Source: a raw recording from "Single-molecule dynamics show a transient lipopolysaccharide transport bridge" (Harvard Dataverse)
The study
The authors image single dye-labelled subunits (LptA, B, C, D or E) of the machine that carries LPS from the inner to the outer membrane, in bacteria inferred to be live Escherichia coli. Fast recordings serve tracking; slower ones serve spot lifetimes.

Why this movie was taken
It is one of many tracking recordings comparing cells with and without arabinose induction of LptC(G153R), a mutant with disrupted binding to LptA. This is the uninduced control; no stimulus is given during the movie. Grey: labelled LptC, the inner-membrane-anchored subunit (tag and dye unknown). Cell outlines are not shown. TIRF lights only the cell side next to the coverslip. 150 frames, 0.10 s apart (100 ms exposure), 0 to 15.2 s, the start of a 41 s recording. Single panel: a spot-rich 30.7 µm crop, enlarged 2x to 0.080 µm per pixel, lightly smoothed, static background subtracted, fixed contrast (brightest objects saturate), no bleach or drift correction. Brightness and spot counts cannot be compared between movies. Spots may vanish by bleaching, blinking or leaving the lit zone; some may be dye on the glass.

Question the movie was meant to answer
How do labelled LptC molecules behave over time in cells where the mutant LptC is not induced?

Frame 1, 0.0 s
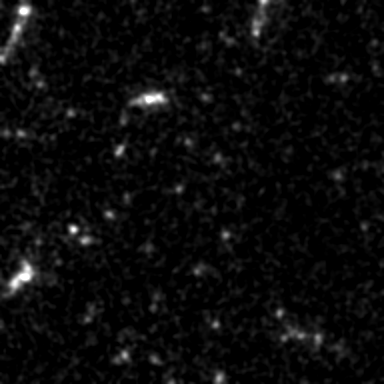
The system is the Lpt machine of living E. coli, which carries LPS across the periplasm to the outer membrane. From earlier structural and biochemical work, the ATPase LptB, with LptF and LptG, pulls LPS out of the inner membrane; LptC, anchored there by one helix, passes it to LptA, whose stacked jellyroll folds span the periplasm to LptD/E. LptC movement can therefore report on assembly: a subunit built into a complete bridge is tethered to the slow-moving outer membrane and should barely move, whereas one outside a bridge should diffuse in the inner membrane. LptC(G153R), which binds LptA poorly, tests that link; here it is uninduced, giving the baseline.

At the start, labelled LptC appears mostly as scattered, separate spots, probably one or a few molecules each, with single-molecule identity still to be shown by one-step loss. A few elongated bodies, roughly 3 to 5 µm long and so about cell-sized, hold many overlapping signals; these are probably heavily labelled cells, although dye clumps are possible. Fainter, smeared spots could be LptC moving within the 100 ms exposure, or molecules higher in the TIRF field. One frame cannot separate bridged from free LptC, and without outlines some spots may be dye on glass.

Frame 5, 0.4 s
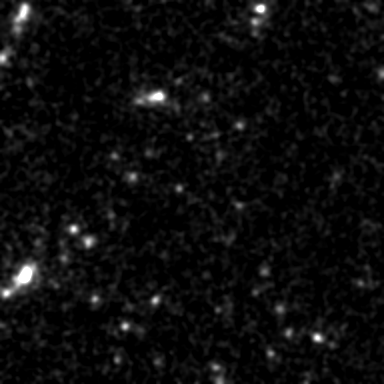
LptC already shows two behaviours: some molecules are held in place while others keep moving in or along the membrane. One bright spot near the most heavily labelled body stays put within about 0.1 µm in every frame, as does a fainter one near the middle of the field. That is what LptC tethered in a bridge should do, but dye stuck to glass would look the same. The bright spot's neighbour wanders by 0.2 to 0.3 µm, so it is at most loosely confined.

Within the cell-sized bodies, LptC signal rearranges between 0.1 s frames while the bodies stay in place. The heavily labelled one draws into a compact patch, and a separate focus brightens at its end by 0.3 s. This argues against rigid dye clumps and fits several LptC molecules diffusing in a shared inner membrane, though blinking probably contributes.

Another held spot fades by 0.3 to 0.4 s; with this noise, bleaching, blinking and release cannot be told apart.

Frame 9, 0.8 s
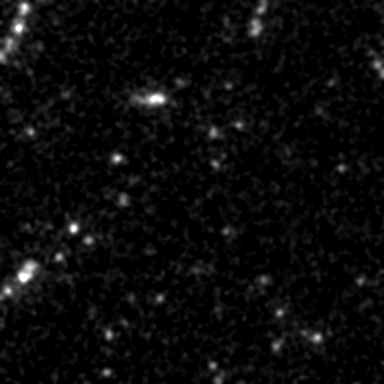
LptC keeps showing a spread of mobilities rather than one. The bright spot beside the most heavily labelled body still sits within about 0.1 µm, so some LptC (or dye on glass) is firmly held. Its neighbour drifts about 0.4 µm away by 0.6 s and is back by 0.8 s, which excludes glass-stuck dye and suggests slow or loosely confined movement in the membrane. A third, closer to the body, is smeared at 0.5 s, then sharp and nearly still from 0.6 s. If it is one molecule, it may have been captured by a partner, but three frames cannot show that a bridge formed.

Held signals also end: the faint spot near mid-field is gone by 0.5 s, from bleaching, blinking or release.

The heavily labelled body resolves into separate foci by 0.8 s, so its earlier compaction was transient. Another shows a row of foci along about 4 µm, fitting LptC distributed along a cell.

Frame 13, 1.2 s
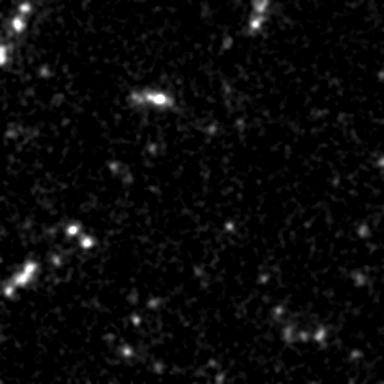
LptC appears to switch between looser and tighter movement within tenths of a second. Next to the steadily held bright spot, the wandering neighbour dims into a smear at 0.9 s, brightens at 1.0 s, and by 1.2 s is a compact focus nearly as bright, about 0.2 µm from where it was at 0.8 s. Slower movement would concentrate its light and could mean a new tether, but a second molecule arriving or a shift deeper into the TIRF field would also brighten it.

The third spot argues against lasting capture: it breaks up at 1.0 s, and only a dim signal is back near its place at 1.2 s. Another LptC signal drifts roughly 0.7 µm while dimming, as a slow membrane diffuser might.

Foci keep rearranging along the cell-sized bodies. Elsewhere, by 1.2 s, two extra spots line up with a previously isolated one over about 2.5 µm. The rod-like outlines traced by LptC signals place the isolated spot on a different rod, so these are probably molecules in neighbouring cells that touch, brought into view by diffusion or blinking.

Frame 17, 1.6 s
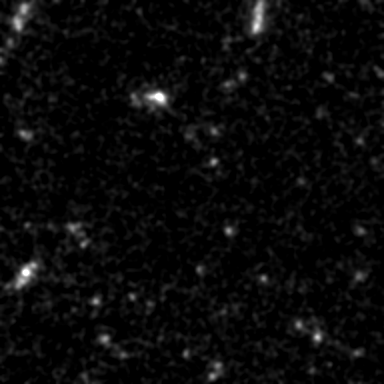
Two bright LptC signals beside the most heavily labelled body weaken while other molecules settle. One smears at 1.3 s, the other is elongated by 1.5 s, and at 1.6 s only dim, ragged signal remains at both places. Spreading before fading suggests mobile or several overlapping molecules rather than one dye bleaching in place, which weakens the earlier idea that the loosely held molecule gained a lasting tether. The two lie on different rod-shaped outlines, so one cell lifting out of the TIRF field would not explain both; separate movement, blinking or bleaching is likelier.

In the other direction, an LptC signal appears at 1.3 s a few micrometres from that body and stays within about 0.1 µm through 1.6 s, as expected if LptC were captured, though a dye recovering from a dark state fits too. Another, between mid-field and the loose row of spots, is in place for most of the interval; bridged LptC and dye on glass both fit. The heavily labelled body shrinks to one main focus with a dim tail, through redistribution, blinking or bleaching.

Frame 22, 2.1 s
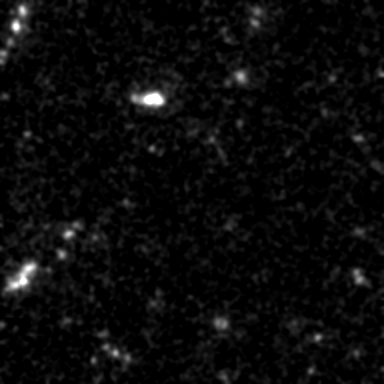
LptC still shows held and mobile populations side by side. In the lower part of the field, one molecule stays within about 0.2 µm through 2.1 s, while its neighbour slides about 0.7 µm by 1.9 s and fades, as an untethered inner-membrane protein could. A third spot sits still from 1.6 to 2.0 s, then disappears within one frame. That abrupt loss fits one dye bleaching or blinking, although release is possible. The held spot between mid-field and the loose row dims at 1.7 s, briefly returns in place at 2.0 s and fades again, so disappearance alone cannot be read as bridge disassembly.

Beside the heavily labelled body, the bright focus that had nearly faded is back close to its site at 1.7 s. It is now clearly dimmer and moves a few tenths of a micrometre, so one of two dyes may have gone, or the molecule is held less tightly.

Two heavily labelled bodies re-brighten and reshape between compact and elongated within 0.1 to 0.2 s, so their earlier shrinkage was not mainly bleaching; diffusion and blinking of many LptC molecules fit better. A third, rod-like body instead dims progressively to two weak foci, through bleaching or exit from the TIRF field.

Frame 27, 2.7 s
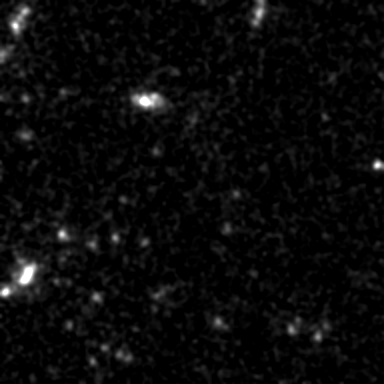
LptC in these uninduced cells keeps both a firmly held population and a loose one, with signals joining and leaving each. In the lower field, one molecule stays within about 0.1 µm throughout and another within about 0.3 µm, as bridged LptC could, though dye on glass remains possible for the first. Near the field edge, a faint, smeared signal persists in place until 2.6 s, then becomes a sharp, bright focus at 2.7 s. That could be tighter capture, or a second dye switching on.

Beside a heavily labelled body, two neighbouring LptC signals merge by 2.4 s into one compact focus, while other spots appear farther along and stay roughly in place. A held spot between this group and the body vanishes after 2.4 s, so bleaching, blinking or release all fit.

The rod-like body that had dimmed to two weak foci recovers as a continuous streak, so bleaching alone cannot explain that loss; LptC re-entering the TIRF zone or blinking probably does.

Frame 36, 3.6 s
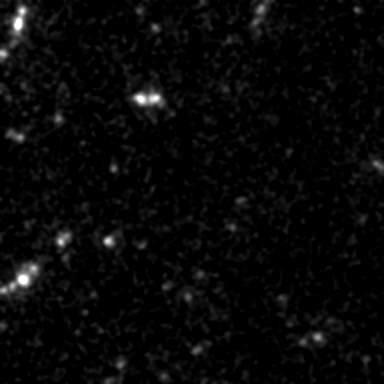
LptC in these uninduced cells still shows contrasting mobilities. In the lower field, one molecule stays within about 0.1 µm throughout, as bridged LptC could, though dye on glass fits too. In the row beside the heavily labelled body, one LptC signal creeps about 0.4 µm by 3.1 s, while its neighbour holds position and then disappears by 3.2 s. The first can be followed frame by frame to 3.5 s, then steps about 0.5 µm the same way to become the bright focus at 3.6 s. It is therefore probably one mobile molecule, pausing and moving along the membrane. The row's outermost spot is weak at 3.3 s but back nearly in place by 3.5 s, which favours blinking over release.

The edge signal that sharpened at 2.7 s is gone by 2.9 s, returns in place at 3.3 s, then dims and blurs, so my suggestion of tighter capture there is now weak. LptC in the heavily labelled bodies keeps regrouping; one alternates between fused and paired foci, while the rod-like body dims again, so its recovery was brief.

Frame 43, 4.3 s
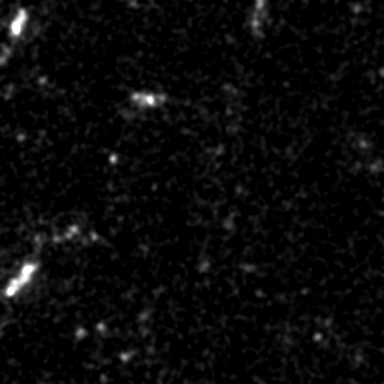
LptC in these uninduced cells still ranges from firmly held to freely moving. In the lower field, one molecule stays within about 0.1 µm for the whole interval, as bridged LptC could, though dye on glass still fits. Another molecule, lower down, creeps about 0.7 µm while staying sharp, too far for stuck dye and more like a loosely confined membrane protein.

Beside the heavily labelled body, an LptC signal stretches at 3.9 to 4.1 s and refocuses at 4.2 s about 1.4 µm from its 3.7 s position, at the other end of its rod-shaped outline, as a molecule diffusing the length of a cell could. At 4.3 s a string of weak foci spans about 4.5 µm, but it crosses the gap between this rod and the next, so at least two cells contribute. The bright neighbour on that next rod shifts only about 0.5 µm before disappearing at 4.2 s, through bleaching, blinking or release.

Elsewhere, an LptC signal brightens at 4.1 s and holds through 4.3 s: capture or dye recovery. The heavily labelled body changes from one dominant focus to three, then a streak, so its LptC keeps redistributing.

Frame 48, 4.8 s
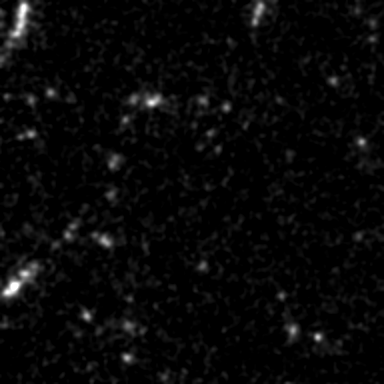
LptC in these uninduced cells keeps the same split between held and mobile behaviour. The firmly held molecule in the lower field remains within about 0.1 µm, as a bridge tether or dye on glass would allow. Its neighbour appears at 4.4 s, is missing at 4.6 s and returns brighter, about 0.3 µm from its last place, so blinking or brief movement explains this better than lasting release. Farther along, two LptC spots fade by 4.6 s. The sharp molecule that was creeping until 4.3 s now stays within about 0.3 µm, so the same LptC apparently slows without being lost, as loose or intermittent confinement would allow.

Beside the heavily labelled body, five foci spread over about 5.6 µm, then keep a gap of roughly 2 µm from 4.5 s. LptC signals there outline at least two rods end to end, so the gap separates cells. The outer focus sharpens at 4.5 s, smears at 4.7 s and refills nearly in place, suggesting loose confinement or exchange of molecules. In the heavily labelled body, one half dims by 4.7 s while the other stays bright, through redistribution, blinking or bleaching.

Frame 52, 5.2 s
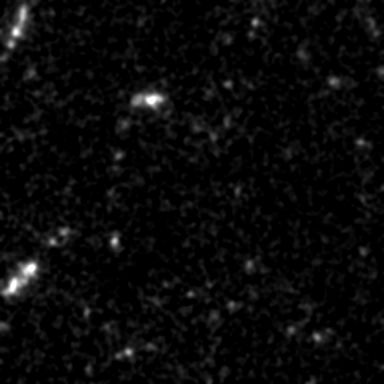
LptC in these uninduced cells again combines long-held molecules with slow drifters. In the lower field, the firmly held molecule and its dimmer neighbour both stay within about 0.2 µm, as do two others near the field's edge; bridge tethers or dye on glass would look alike here. By contrast, a molecule lower down creeps steadily about 0.4 µm in 0.4 s while staying sharp, which glass-stuck dye should not do, so it is probably loosely confined in the membrane.

In the row beside the heavily labelled body, one LptC spot holds within about 0.2 µm from 4.9 s while its partner drifts roughly 0.5 µm toward it. Different mobility so close together argues against whole-cell motion. The row's outer focus fades at 4.9 s and a compact one appears at 5.2 s, about 0.8 µm away, possibly a different molecule.

The body's dim half refills: LptC signal curves around its end at 5.1 s, suggesting membrane at a cell pole, then gathers into a focus there. Redistribution or blinking therefore explains that dimming better than bleaching.

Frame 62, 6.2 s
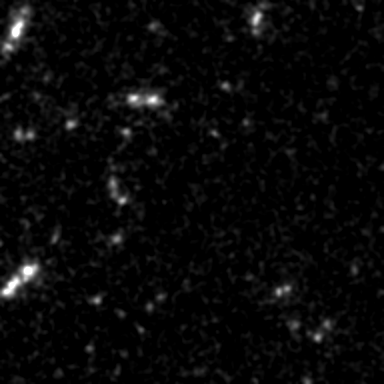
LptC in these uninduced cells again spans long holding and rapid dispersal, now in adjacent cells. Beside the heavily labelled body, the outer focus, on its own rod-shaped outline, stays within about 0.2 µm from 5.2 to 6.2 s, fading late, apart from a second focus flashing beside it at 5.5 s. The inner pair, on the next rod, spreads apart by 5.4 s and is barely detectable by 5.7 s. The outer focus could be bridged LptC; the inner pair looks more like free membrane protein, though blinking may add to its loss. The lower field's firmly held molecule flickers but stays within about 0.1 µm.

In another body, two foci about 1.6 µm apart keep their places while trading dominance between 5.5 and 5.9 s. Few membrane proteins diffuse that far so quickly, so blinking or local exchange is likelier; I probably credited too much of such reshaping to LptC travelling along cells.

Elsewhere, a faint pair strengthens from 5.4 s into a bright, elongated focus by 6.0 s, probably several LptC molecules gathering, entering the TIRF zone or leaving dark states.

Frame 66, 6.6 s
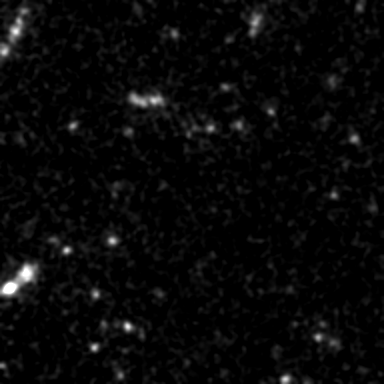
LptC in these uninduced cells keeps turning over while some molecules settle. Below the most persistent bright body, a hook-shaped cluster about 2 µm long breaks into separate foci at 6.3 s, then loses them progressively until almost nothing is left at 6.6 s. Because the foci fade roughly where they stood, bleaching, blinking or leaving the TIRF zone fits better than LptC travelling together.

A close pair elsewhere becomes one spot at 6.4 s that is brighter than either member had been, so the two probably met within one resolution-limited spot rather than one being lost. It then nearly vanishes at 6.6 s, through movement, blinking or bleaching.

Meanwhile, an LptC signal appears at 6.4 s beside a heavily labelled body and sharpens within about 0.25 µm, as capture or dye recovery would allow. In the lower field, a curved string about 3 µm long flashes at 6.5 s, but only one of its foci, already present at 6.4 s, stays bright and in place. Several rods crowd together here, so the string may span more than one cell. The long-held molecule still has not moved.

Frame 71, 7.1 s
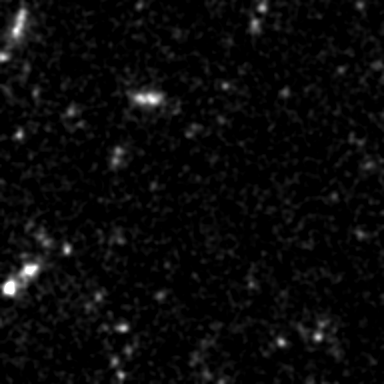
LptC in these uninduced cells can leave a held state, or at least stop looking held. In the lower field, the focus that outlasted the curved string stays within about 0.1 µm from 6.6 to 7.0 s, then lies about 0.4 µm away and is stretched at 7.1 s. If this is the same molecule, it was not dye stuck to glass, and its tether may have loosened; a second molecule replacing it fits too.

Beside the heavily labelled body, one LptC spot stays within about 0.1 µm throughout. Its neighbour, about 1.5 µm away, is sharp at 6.7 to 6.8 s, dims in place and is gone by 7.0 s, so bleaching, blinking or release all fit. A third creeps about 0.7 µm by 6.9 s while fading, more like a slow membrane diffuser.

The row beside the mid-upper body disperses by 6.9 s, but a molecule just above it holds position, as does the long-held one.

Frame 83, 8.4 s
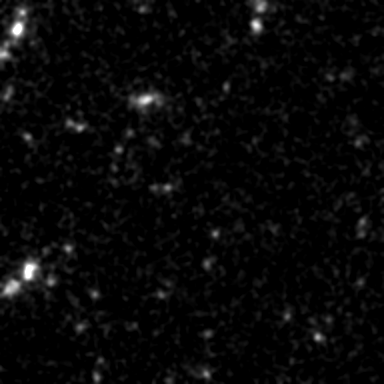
LptC in these uninduced cells shows sustained holding next to slow drift, now over about a second. Beside the heavily labelled body, one molecule stays within about 0.2 µm throughout. A second, roughly 1.6 µm away on a neighbouring rod, sharpens by 7.2 s close to where one had faded at 6.9 s, holds within about 0.1 µm through 8.2 s, then shifts, dims and is lost by 8.4 s. Recovery of the same dye would explain its start as well as a new capture would; the shift at its end could be loosening of a tether, or simply noise in a fading spot.

In the lower field, the long-held molecule has still not moved, while a signal about 3 µm away creeps some 0.8 µm from 7.5 to 8.4 s. That rules out whole-field drift and suggests LptC loosely confined in the membrane.

The focus stretched at 7.1 s smears at 7.3 s, then holds again until 8.2 s, but about 0.4 µm from its earlier site. LptC released and caught again nearby would do this; a second molecule would too. LptC in the heavily labelled body fills the gap between its end foci, then separates again by 8.4 s, through redistribution or blinking.

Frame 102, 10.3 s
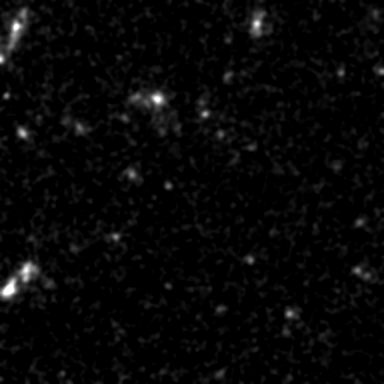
Several long-held LptC molecules stop being held in this interval. Beside the heavily labelled body, the molecule fixed since about 6.4 s starts to wander at 8.7 s and ranges over about 1.3 µm along its rod-shaped outline before dimming at 10.3 s. If it is one molecule, it was not dye on glass, and a lost tether would explain the change. In the lower field, the molecule held since the start fades and shifts about 0.4 µm before disappearing at 9.3 s. In the upper field, another long-held signal moves off at 9.2 s; LptC signal is about 1 µm away by 9.7 s. A second molecule replacing the first could mimic each case. Other spots stay within about 0.1 µm meanwhile, so the field did not shift.

Left of mid-field, a sharp spot holds within about 0.2 µm despite dimming at 9.4 s. Another signal appears near 9.0 s, is missing at 9.4 and 9.7 s, and returns within about 0.3 µm at 10.0 s: blinking, or a second LptC captured at the same site.

The heavily labelled body's brightest LptC signal switches to the opposite end by 9.0 s on an unchanged axis, consistent with redistribution or blinking within a cell.

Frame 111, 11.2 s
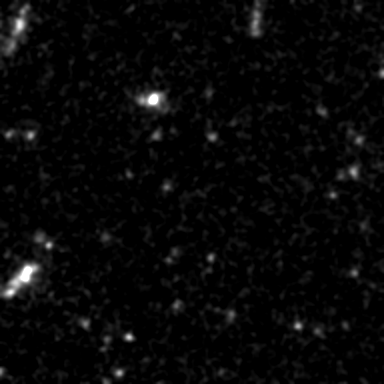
LptC in these uninduced cells still divides between held and loosely moving molecules. The sharp spot left of mid-field, apparently the one held since before 8.4 s, stays within about 0.2 µm, brightening around 10.9 s and dimming by 11.2 s. Bridged LptC or dye on glass fits, so brightness alone does not report binding.

Below it, an LptC signal shifts about 0.9 µm between 10.4 and 10.6 s, with both places lit for two frames, then lingers within roughly 0.4 µm apart from a gap at 10.9 s. Because old and new places glow together, two molecules trading brightness fit at least as well as one that diffused and was then confined.

By 10.8 s several LptC spots are clear along about 5 µm near the field's edge, and most stay nearly in place through 11.2 s. They fall on several separate rod-shaped outlines, so these are different cells, each gaining signal by dye recovery, capture or entry into the TIRF zone. Beside the heavily labelled body, another sharpens by 10.9 s and holds within about 0.1 µm. The body's dominant signal again changes ends without its axis moving, as local exchange or blinking would allow.

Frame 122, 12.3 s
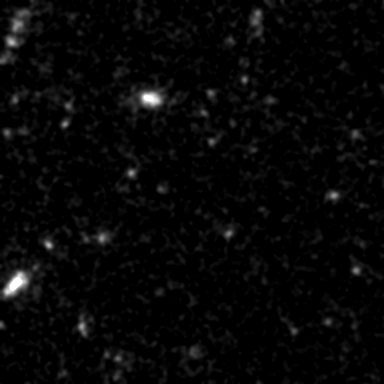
LptC in these uninduced cells shows a clear range of tethering within a few micrometres. Beside the heavily labelled body, the molecule that had just sharpened stays within about 0.1 µm for the whole 1.1 s, as bridged LptC or dye on glass would. About 4 µm away, another LptC signal shifts roughly 0.7 µm and back by 11.6 s, is missing from 11.8 s, and is present again near its old place at 12.3 s, suggesting loose confinement plus blinking or exchange.

Below the body, a held spot is sharp through 11.6 s and gone by 11.8 s: bleaching, blinking or release. Its neighbour instead spreads into an arc about 1.5 µm long without leaving, as LptC moving along curved membrane might.

Of the row near the field's edge, one spot holds within about 0.2 µm throughout, while the brightest pair is lost early. In the heavily labelled body, LptC signal shifts ends over about 0.5 s through intermediate foci, so redistribution may contribute alongside blinking.

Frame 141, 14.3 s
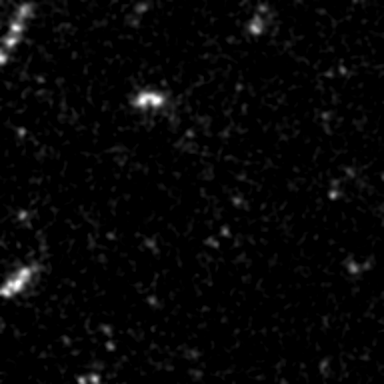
LptC in these uninduced cells loses one of its longest clear holds, while neighbouring molecules move more freely. Beside the heavily labelled body, the molecule already held since about 11 s stays within about 0.1 µm until 13.3 s, is slightly shifted and weaker at 13.7 s, broadens at 14.0 s and is gone by 14.3 s. Broadening before loss hints at release from a tether, but a dim spot in this noise can look broad, so bleaching fits too.

Its outermost neighbour, about 4 to 5 µm away, shifts roughly 0.6 µm inward and then 0.9 µm back by 13.0 s, holds at 13.3 s and fades: loose movement, then perhaps brief confinement, if it is one molecule. Near the field's edge, another LptC spot keeps its place throughout despite flickering, as a bridge or dye on glass would.

Within the body, one focus toward its inner end persists from 12.6 to 14.0 s while the rest rearrange, suggesting held and mobile LptC within one cell.

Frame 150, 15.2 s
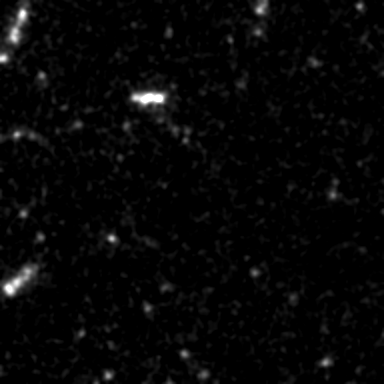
LptC in these uninduced cells ends this stretch as it began, with held and mobile molecules close together and no visible trend toward either. Bright single spots are about a third fewer than at the start, probably because dye has bleached.

About 10 µm from the lower heavily labelled body, one LptC signal stays put at steady, modest brightness, nearly triples for one frame at 14.6 s, and is about 0.9 µm away a frame later. It then dims and lingers some 0.6 µm from its old place. The sudden brightening favours a second molecule arriving or switching on over one LptC slipping a tether. Below it, another spot vanishes at 14.7 s but is back within about 0.1 µm by 14.9 s, more like blinking than release. A faint signal between it and the body brightens from 14.8 s within about 0.3 µm, by capture or dye recovery.

Near the field's edge, a compact focus creeps about 0.6 µm from 14.8 s and is joined by a faint arc about 4 µm long, in the last frame only, as LptC spread along a curved cell envelope might. Both brightest bodies rearrange their LptC without changing axis.

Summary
The Lpt machine carries LPS from the inner to the outer membrane. From other work, LptC hands LPS to LptA, whose chain reaches LptD/E (PMC7237710); a bridged LptC should barely move, whereas a free one should diffuse. In these uninduced cells, held and mobile LptC coexist throughout, with no trend in their balance. In the lower field, one signal kept its site to within about 0.1 µm from 0.0 to 9.1 s, then shifted about 0.4 µm as it faded. Others crept, as between 3.6 and 5.2 s and between 7.5 and 8.4 s, like loosely confined membrane protein. Holds ended in two ways: by loss in place, or with a shift of about 0.3 to 0.4 µm, near 8.7, 9.1 and 13.7 s. Spots also returned to their sites, so blinking accounts for some turnover. Over the 15 s, LptC signals together trace rod-shaped outlines, so most of the dye is on cells, and bright spots fell from about 23 to 15 per frame, probably by bleaching. In the cell-sized bodies, foci rearranged while the bodies stayed in place.

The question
The movie answers this partly. Labelled LptC is heterogeneous. Among well-separated spots, about 40% have a spot within 0.16 µm in the next frame, against 3% by chance; about a quarter have their nearest one 0.16 to 0.64 µm away, and the rest have none that close. These shares are similar in each third of the movie, and the near-immobile share is similar in another uninduced recording. About 40 holds lasted a second or more. Fixed neighbours exclude whole-field drift. A bridged-plus-free mixture would explain this, but the movie does not show which holds are bridges. TonB, another inner-membrane protein, is confined to about 0.27 µm without any Lpt bridge (PMC5147803), and dye on glass, blinking, bleaching and molecule exchange remain possible. Since dyes bleach within seconds, hold times are not bridge lifetimes, and the mutant's effect needs matched induced recordings and tracking across many cells.

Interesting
1. A molecule beside the lower heavily labelled body is held within about 0.1 µm from 6.4 to 8.6 s, then ranges over 1.3 µm along its rod until 10.3 s without a gap in the signal. This is the movie's best candidate for tether release and argues against dye on glass. A second molecule taking over is the main alternative. Sparser labelling, faster imaging and the LptC(G153R) comparison would test it.

2. Four of the longest holds, in separate places, end between 8.6 and 9.2 s, three with a shift and one in place, while other spots stay fixed. With so few holds this may be chance, and I would not read it as a shared signal. Timing of hold endings across many recordings would settle it.

3. A few cell-sized bodies carry far more LptC signal than their surroundings. Scattered signal falls by nearly half over 15 s, yet the two brightest complete or nearly complete bodies keep about 90% or more, though display saturation hides some loss. A larger pool of dye, higher expression, dye uptake by damaged cells or exchange into the lit zone could do this. Viability and membrane stains, with unsaturated images and total LptC per cell, would separate these.

